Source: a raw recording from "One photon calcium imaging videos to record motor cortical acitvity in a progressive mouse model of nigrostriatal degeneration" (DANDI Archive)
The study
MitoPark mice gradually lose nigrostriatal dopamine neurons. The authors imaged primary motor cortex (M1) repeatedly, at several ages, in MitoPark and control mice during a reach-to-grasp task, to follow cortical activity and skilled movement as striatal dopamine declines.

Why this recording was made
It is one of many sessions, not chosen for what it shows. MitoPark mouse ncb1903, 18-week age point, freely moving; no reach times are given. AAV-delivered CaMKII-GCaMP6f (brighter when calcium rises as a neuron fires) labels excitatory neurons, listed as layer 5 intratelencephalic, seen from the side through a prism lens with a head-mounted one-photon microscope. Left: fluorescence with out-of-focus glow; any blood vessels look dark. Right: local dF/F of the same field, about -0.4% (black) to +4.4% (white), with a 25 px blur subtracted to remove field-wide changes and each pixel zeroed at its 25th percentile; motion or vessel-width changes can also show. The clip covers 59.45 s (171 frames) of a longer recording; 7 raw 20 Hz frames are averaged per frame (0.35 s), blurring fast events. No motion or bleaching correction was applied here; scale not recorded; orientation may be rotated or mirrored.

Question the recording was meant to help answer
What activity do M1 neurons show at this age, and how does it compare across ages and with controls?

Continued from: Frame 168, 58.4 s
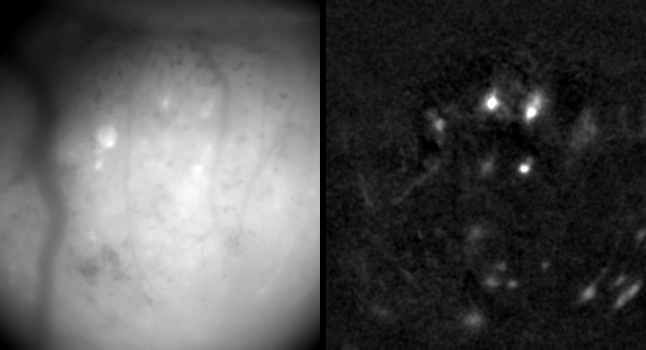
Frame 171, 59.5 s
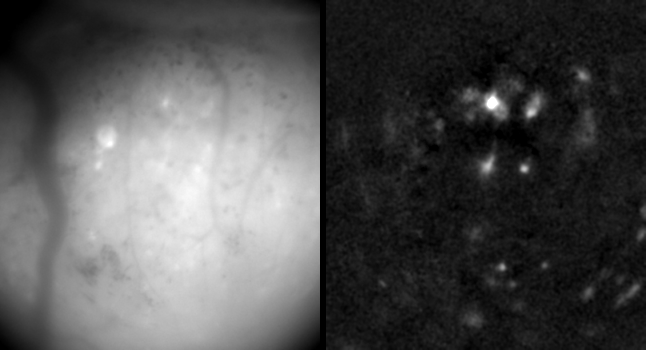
M1's upper leader keeps firing while two of its companions wane and another pyramidal neuron takes over nearby. The leader grows slightly broader and brighter through 59.5 s, so it probably continues bursting. Softer patches build around it, consistent with blurred cells or neuropil joining in, though its own scattered light may contribute.

The central neuron dims steadily over about a second, compatible with calcium clearance after its burst. Its left neighbour climbs from faint at 58.4 s to bright by 59.1 s, and a tapering process then extends upward from it, probably an apical dendrite invaded by spikes. An upper-right cell also appears by 59.1 s. Far below, one small cell brightens at 58.8 s as its lower-left neighbour fades.

The upper-left cell fades while the tissue shift is still near its size at 58.4 s, as expected for calcium decaying after a brief burst. Across this minute, M1 repeatedly reassigns activity among neighbours, but whether that is altered by dopamine loss requires behaviour, other ages and controls.

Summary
Excitatory M1 neurons take in cortical and thalamic input and fire bursts. Spiking admits calcium, which GCaMP6f reports, so brightness outlasts the spikes. Here small, changing groups of cells carried the activity, with about 5% of active sites near their peak at any moment. Two strong cells at 0.0 s gave way to scattered recruitment at 5.9-7.3 s, an upper ensemble at 8.4 s and a vertical row at 12.9 s. A pyramidal neuron dominated around 20.3 s, another source stayed active from 24.8 to about 30 s, and a triangular cell recurred from 35.0 to 44.8 s. A stacked pair led at 46.5 s, a dispersed group at 48.3-49.3 s, and an upper leader from 54.6 to 59.5 s. Some signals fell by half within 0.3-0.6 s, as after brief bursts; others lasted seconds, probably through repeated spiking. Many active cells also emerged in raw fluorescence, supporting calcium. Tissue shifts (largest near 2.8, 7.3, 14.3, 26.9 and 33.6 s) stayed below about half a pixel: they lit vessel edges but explain little of the compact spots. Focus changes remain possible.

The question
Partly. The movie shows what activity occurs: sparse, staggered and repeatedly reassigned, with brief and sustained episodes. Many M1 neurons can still burst in this 18-week MitoPark mouse. Some cells start together, but across the whole minute sites were no more co-active than when their traces were shifted at random, so shared input is not demonstrated for the population. The same test on single clips gave mixed results: above chance in two 18-week controls and one other 18-week MitoPark mouse, at chance in a second, and at chance in this mouse at 14 weeks. One-minute clips without reach times cannot separate genotype from behaviour, focus or labelling, so neither abnormality nor movement coding can be judged. In other work MitoPark striatal dopamine release is already reduced at 16 and 20 weeks [PMC6940785]; it was not measured here. Blur subtraction removes field-wide synchrony, the within-clip baseline can hide steady firing, and averaging hides fast events. Apparent sparseness or sequence is therefore not a measured firing rate.

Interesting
1. Sites are re-used: about a quarter of the bright sites have at least two well-separated episodes. The lowest cell of the 12.9 s row matches, within a pixel, the persistent source at 28.7 s and an active spot at 0.0 s. The triangular neuron of 15.4 s returns in the 46.5 s pair, and the 20.3 s upper cell is the 54.6 s leader. The row's lowest cell and an upper-right cell were active together both near 12.9 and near 28 s and correlate strongly, but this pair was picked after seeing them. Re-use is very likely, a recurring ensemble speculative. Test with the full recording, shuffled timings and reach alignment.

2. Close neighbours hand over activity (14.7-15.4, 15.4-17.8, 36.0-38.8, 50.0-51.4 s). Local inhibition or different inputs could cause this. I am fairly sure of separate time courses, but not of the mechanism, since blur subtraction can suppress neighbours. Test with two-photon imaging and interneuron silencing.

3. Rising processes can fade while their somata stay bright (20.3-21.3 and 54.6-56.7 s), so a weak dendritic signal simply tracking the soma into background is not enough. Spikes may invade the dendrite less, but focus changes or a second source along the process are as plausible, and the triangular neuron at 15.4-18.2 s did the opposite, dimming in step with its process. Confidence is low. Test with faster two-photon soma-dendrite imaging across ages and controls.

